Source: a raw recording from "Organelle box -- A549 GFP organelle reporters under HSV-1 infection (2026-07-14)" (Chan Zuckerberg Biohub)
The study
Live A549 human lung adenocarcinoma cells, each well carrying one GFP-tagged organelle marker, were left uninfected or infected with mCherry-tagged herpes simplex virus 1 at MOI 3 and imaged on a spinning-disk confocal every 3 h.

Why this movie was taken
It is one of 18 uninfected control fields for this marker (wells A4 and B4), for comparison with 32 infected fields (wells C4 and D4). This field is from well A4, which received no virus. Top left: GFP-tagged MAP1LC3B, a marker for autophagosomes, as a maximum projection that may not span the cells' whole depth. Top right: label-free phase, one plane. Bottom left: the virus's mCherry channel, one plane. Bottom right: Hoechst (DNA), one plane. There are 7 frames, at 0, 3, 6, 9, 12, 15 and 18 h after virus was added to the infected wells; 0.351 µm per pixel. Cells can move, divide or detach unseen between frames. Fluorescence is shown at fixed contrast with gamma 0.7, and the brightest parts can saturate. Bleaching, drift and focus were not corrected. Fields of one well may overlap and are not independent replicates. The field was not chosen for what it shows and may be uneventful.

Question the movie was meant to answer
Without virus, how do the GFP-MAP1LC3B signal, the cells and their nuclei look over 18 h, and does anything change?

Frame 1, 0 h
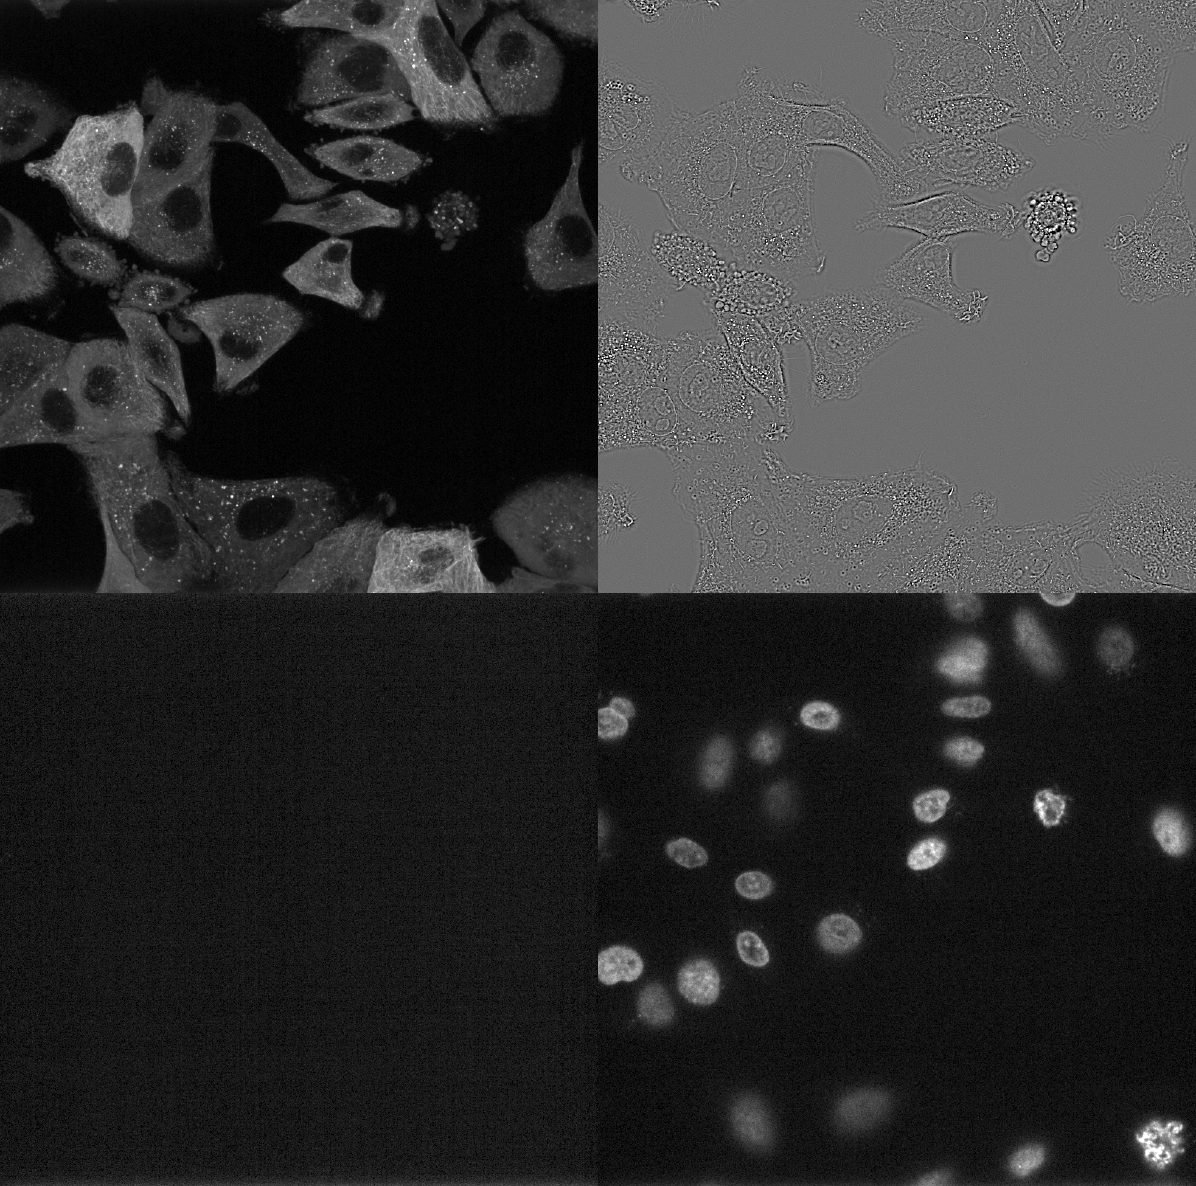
These A549 cells carry GFP-MAP1LC3B (LC3), a reporter of autophagy, the route by which cells wrap cytoplasm in membrane and deliver it to lysosomes. In general, unlipidated LC3 is spread through the cytosol, while LC3 attached to lipid marks autophagosomes as puncta. GFP dims in acidic lysosomes, so puncta mostly report autophagosomes before degradation, and their number alone cannot tell faster formation from slower clearance. HSV-1 is known to interfere with autophagy, partly through ICP34.5 binding Beclin 1. These virus-free cells give the baseline, and their mCherry channel is blank, as expected.

At 0 h most cells are spread and attached in a sparse, patchy layer, with diffuse cytoplasmic LC3, dark nuclei and scattered puncta, consistent with basal autophagy. Expression differs between cells. In the brightest, LC3 lies along a fibrous network, probably microtubules, which LC3 can bind, so brightness there need not mean more autophagosomes.

The culture already has some turnover. One rounded, blebbed cell with clumped, ragged DNA is probably dying, and several narrow cells have blebbed edges. Near the lower right, a broad cell without such blebbing has bright, clumped chromatin, more likely condensing for mitosis than apoptotic, though one frame cannot settle it.

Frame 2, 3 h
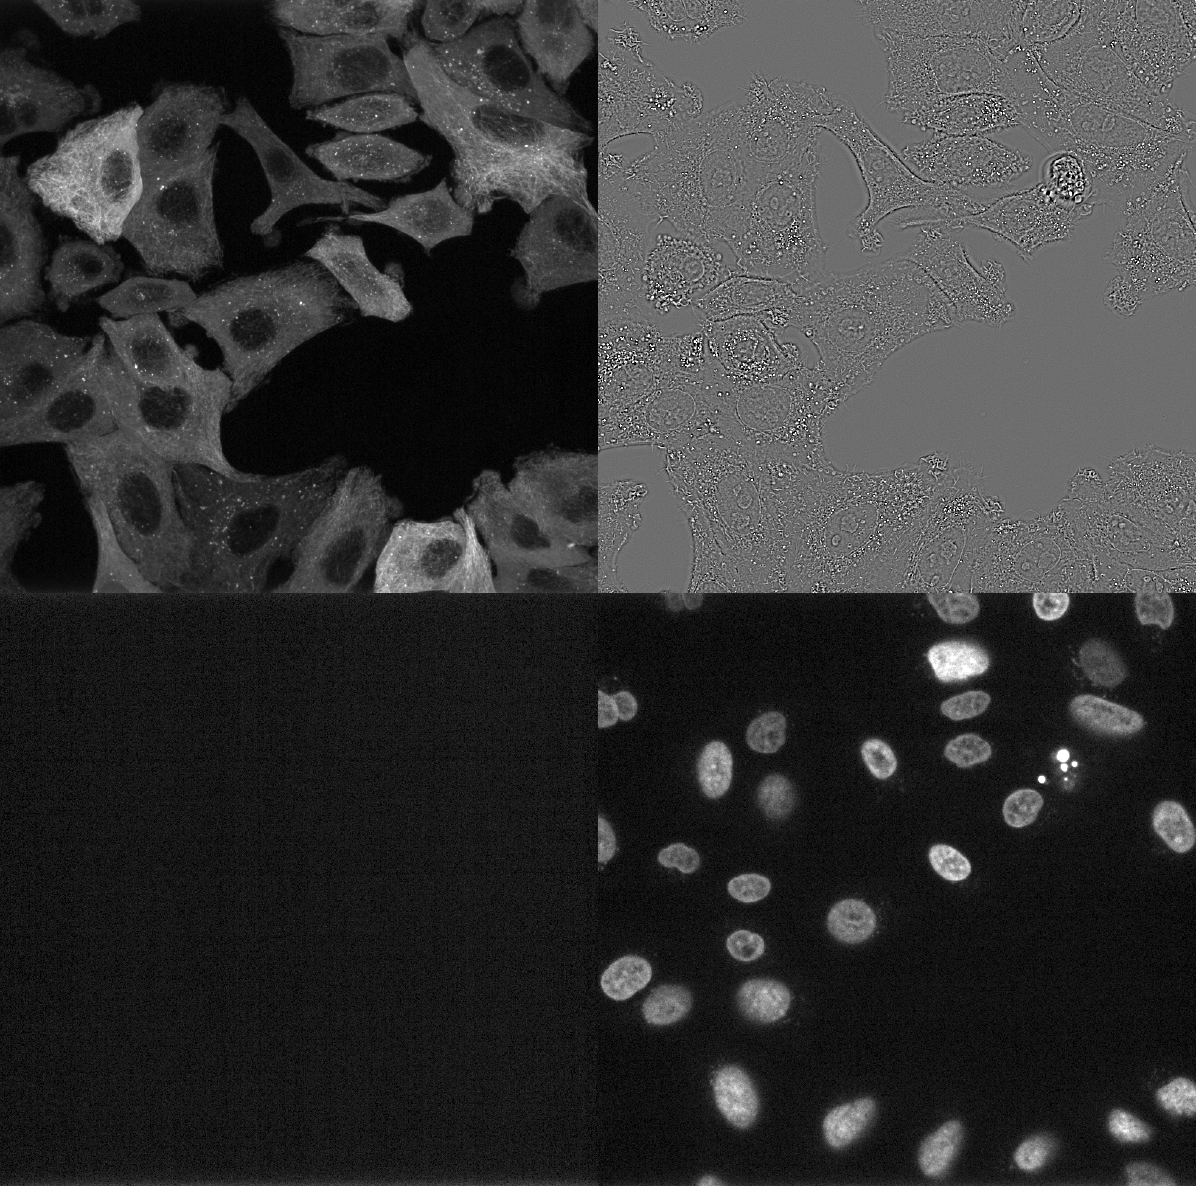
The virus-free cells are spreading and migrating into open space, while one divides and another dies; cell-free area falls from about half the field to a third. The cell rich in fibrous LC3 has crossed from the top toward the dying cell, its nucleus moving about 36 µm. The narrow cell next to the dying one has moved too, its nucleus by about 33 µm, and the cell at the gap's upper edge has broadened toward its neighbours. One of the small blebbed cells on the left has flattened with a smoother margin, while another still blebs. Its blebbing was therefore not a commitment to death, and may reflect incomplete spreading or handling stress.

The clumped chromatin near the lower right has been replaced by neighbouring interphase nuclei in spread cells, supporting mitosis over apoptosis, though the division itself fell between frames. The rounded cell's DNA has collapsed into compact bright balls, as in late apoptosis, and its GFP-LC3 is gone, perhaps through membrane leakage or proteolysis.

LC3 puncta have thinned by about a third per cell area, while fibrous LC3 stays prominent. Autophagosomes may be forming less or clearing faster, perhaps as handling stress fades, but flatter cells and a focus shift, suggested by sharper nuclei, could contribute.

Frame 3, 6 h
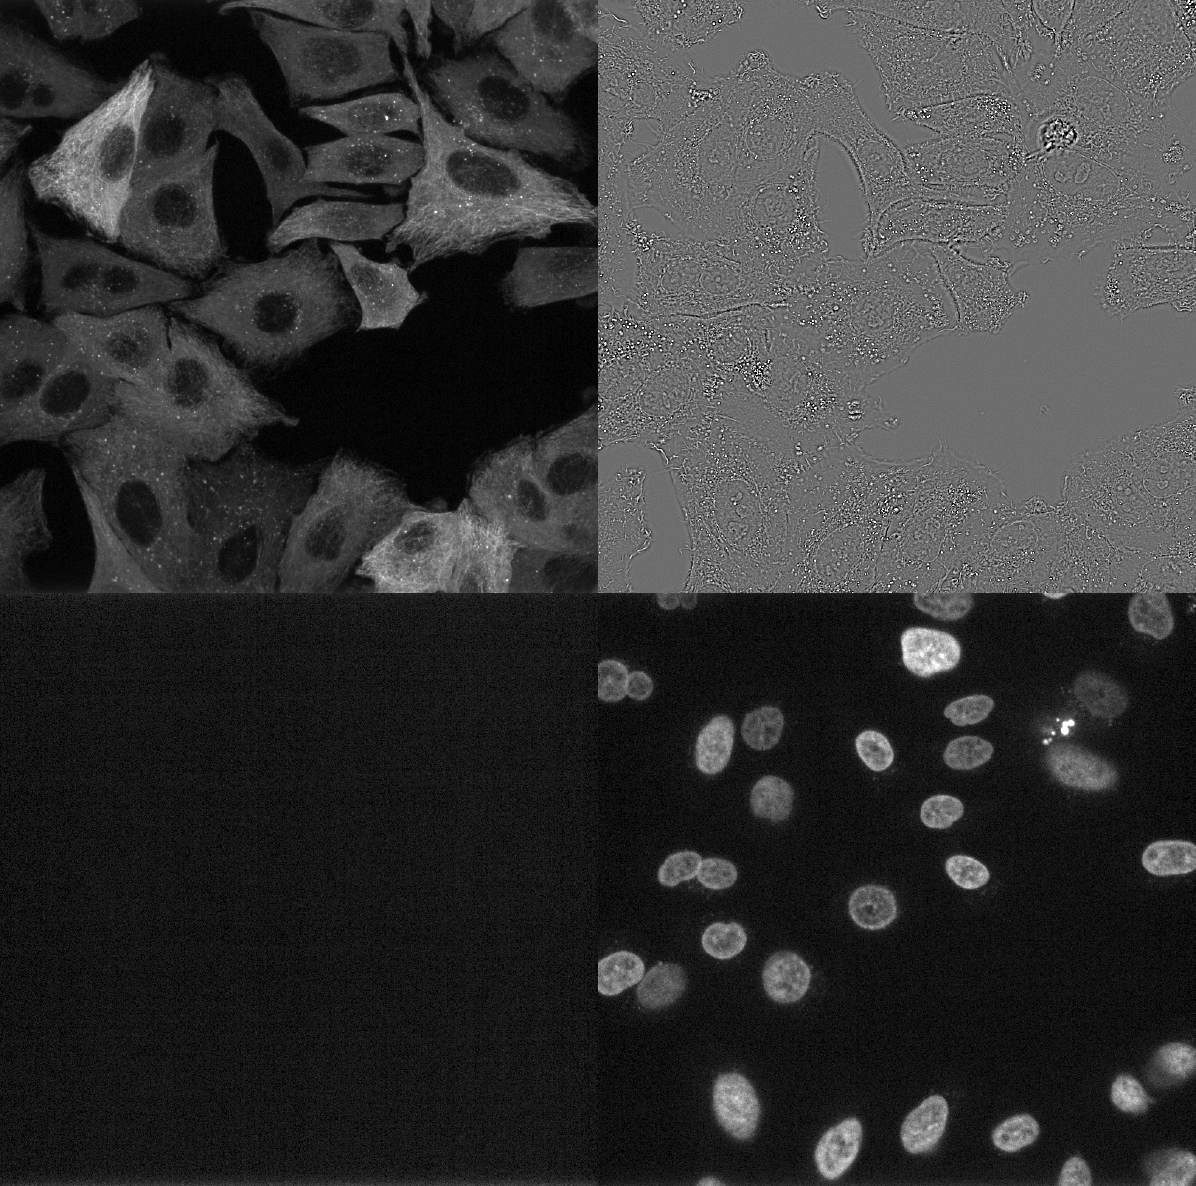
The cells keep crawling and rearranging, with no mitotic chromatin and no clear new death. The narrow cell beside the corpse appears to have followed its long process, its nucleus shifting about 29 µm, while the neighbour rich in fibrous LC3 spread into the space it left. Its nucleus moved about 20 µm and became rounder, with little change in projected area, so the cell's change of direction may explain the shape better than flattening.

The small cell on the left that was still blebbing has flattened too, supporting reversible blebbing. Its nucleus now abuts its neighbour's with no clear LC3 boundary, so the two cells may be closely apposed or overlapping; fusion cannot be excluded from one frame.

The corpse has shrunk in phase and its DNA fragments are more tightly grouped beside two living cells. That fits continued breakdown, and perhaps engulfment, though internalization is not shown.

LC3 puncta persist but have thinned further, to a little over half their initial density, while fibrous LC3 remains conspicuous in several spread cells. The drop seen at 3 h has therefore lasted, as if autophagosome number were settling to a lower basal level; spreading also dilutes puncta over more area, and number alone does not report flux.

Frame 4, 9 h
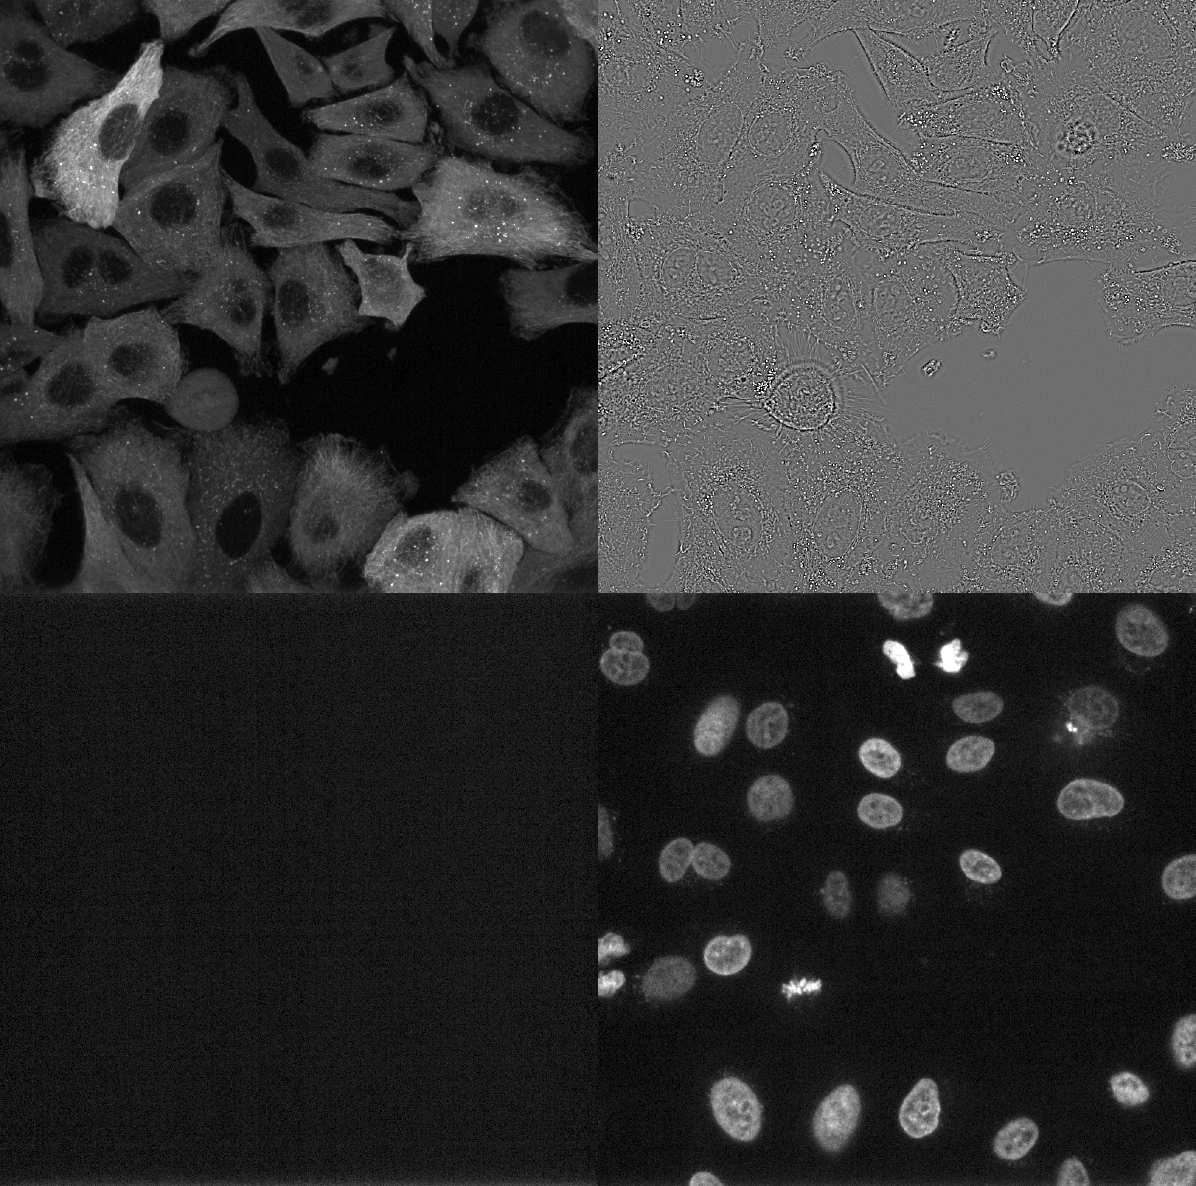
The virus-free cells have entered a burst of division. At the lower left edge of the broad gap, one cell has rounded into metaphase, its chromosomes aligned on a plate and retraction fibres anchoring it to the substrate. Its LC3 fills the former nuclear area, as expected after nuclear envelope breakdown, with few puncta and no fibrous network. Other work finds that new autophagosome formation is repressed in mitosis (PMC7138195). The large, bright nucleus near the top has become two condensed masses in separating daughters, fitting late anaphase or telophase; it may have been in G2 at 6 h. A similar pair at the left edge is probably another division. The central cell has been replaced by two cells with smaller, dimmer nuclei, so it probably divided between frames.

A neighbouring cell migrated about 21 µm and filled the narrow gap. The corpse's DNA has dimmed, perhaps through digestion or by leaving the focal plane, and lies against a living nucleus. That fits engulfment, but a corpse lying on top of the cell would look the same.

The broad fibrous cell now shows more perinuclear puncta and less distinct fibres, so its LC3 distribution is changing without virus; autophagic flux remains unknown.

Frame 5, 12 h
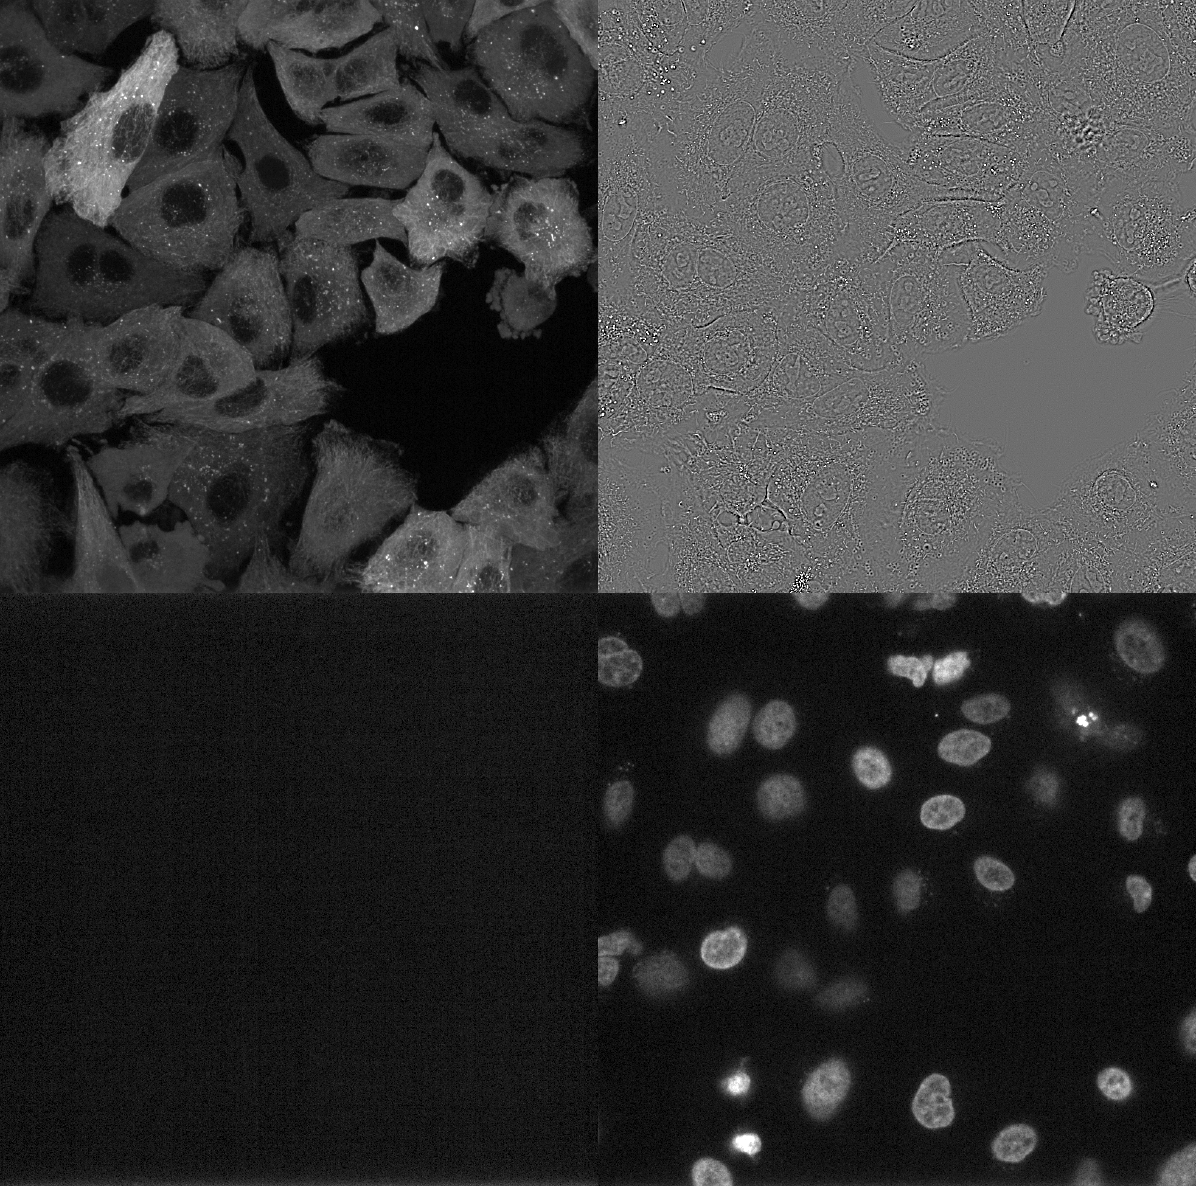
The burst of division continues, and earlier mitoses are finishing. The metaphase cell has become two spread daughters with interphase nuclei and LC3 puncta, so its low puncta count at 9 h was transient. The pairs near the top and left edge are decondensing into irregular nuclei. Below them, a large interphase nucleus has become two compact masses in adjoining cells that exclude LC3 from small nuclear areas, fitting telophase better than apoptosis.

The broad fibrous cell is now two LC3-bright cells whose nuclei are each about half the area of the earlier one, probably daughters; the mitosis itself fell between frames. At the gap's right edge, a rounded, blebbing cell is tethered by a thin strand to a partner at the edge of the field, probably an intercellular bridge late in cytokinesis, so its blebbing need not mean death.

Two dim, probably out-of-focus nuclei now flank the corpse's DNA where there was one, suggesting that this neighbour divided too. LC3 puncta persist through this turnover, without a clear culture-wide shift.

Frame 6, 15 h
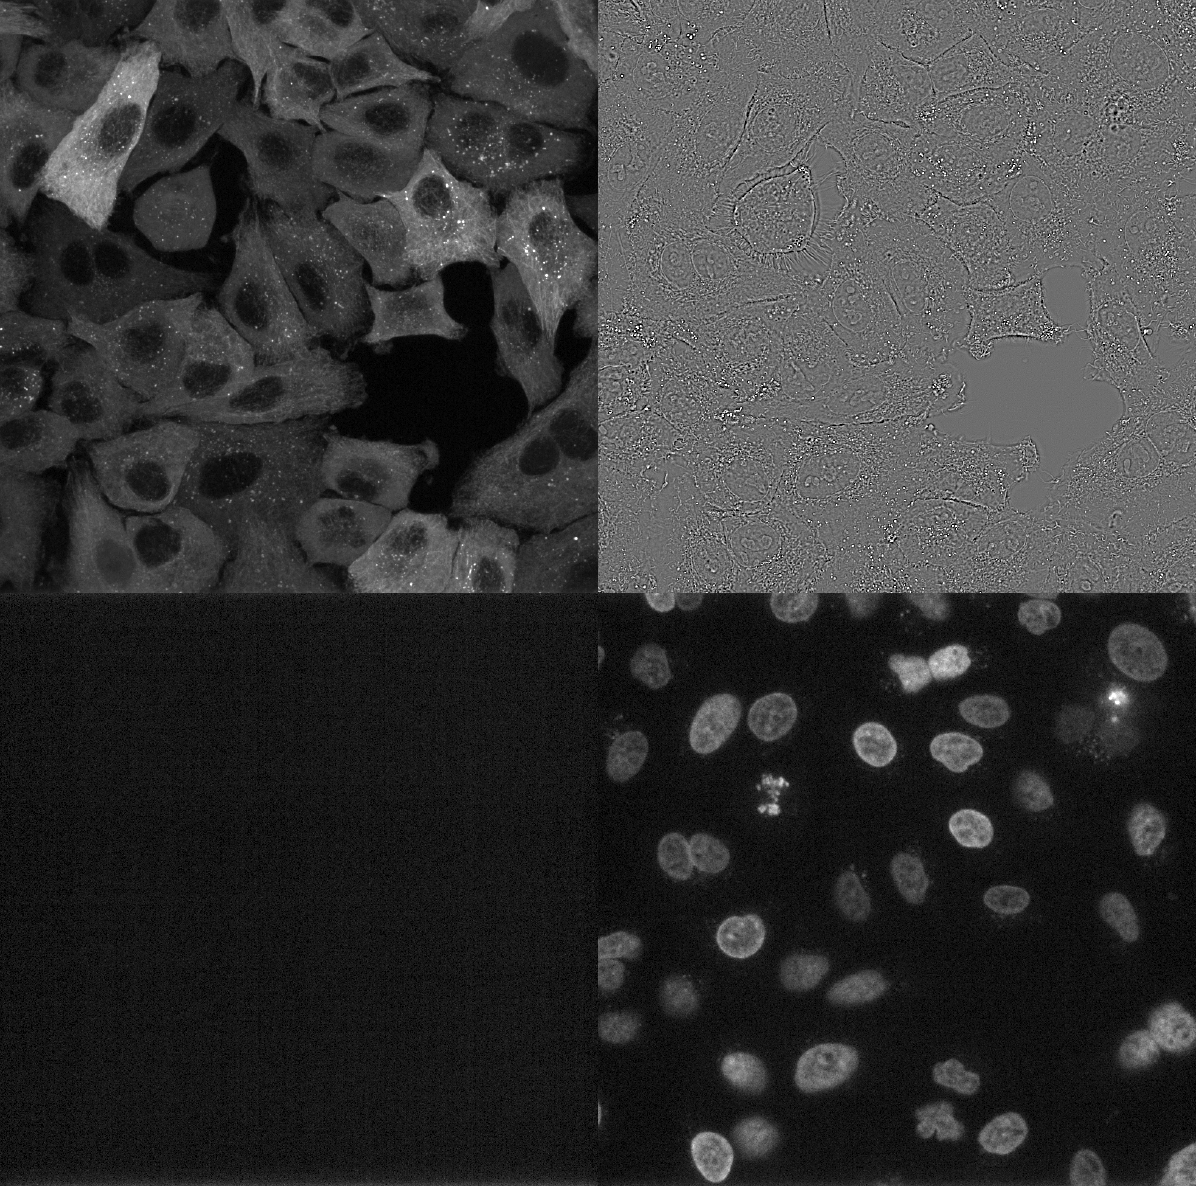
The cells are still dividing and spreading into the gap without virus. One cell on the left has entered mitosis: its interphase nucleus has become scattered condensed clumps, its body has drawn in on retraction fibres, and LC3 fills the former nuclear area. It could be in prometaphase or in anaphase with lagging chromosomes; retained LC3 and the lack of blebbing argue against apoptosis. Unlike the metaphase cell at 9 h, it still holds scattered puncta, perhaps autophagosomes left from interphase.

The compact DNA masses at lower left have expanded into interphase nuclei in spread cells, confirming telophase. The cell below the gap has been replaced by two smaller cells with lobed nuclei, so it probably divided unseen. The blebbing cell at the gap's right edge has flattened and elongated, supporting recovery from cytokinesis.

The corpse's DNA has moved about 14 µm, and its main mass now lies across the border, over the adjacent large-nucleus cell; only a small fragment still overlaps the two flanking nuclei, which share an LC3 territory with bright puncta. Movement between territories weakens the idea that this apparently binucleate cell has engulfed it. Its puncta are probably basal autophagosomes, though LC3 on phagosomes would look similar.

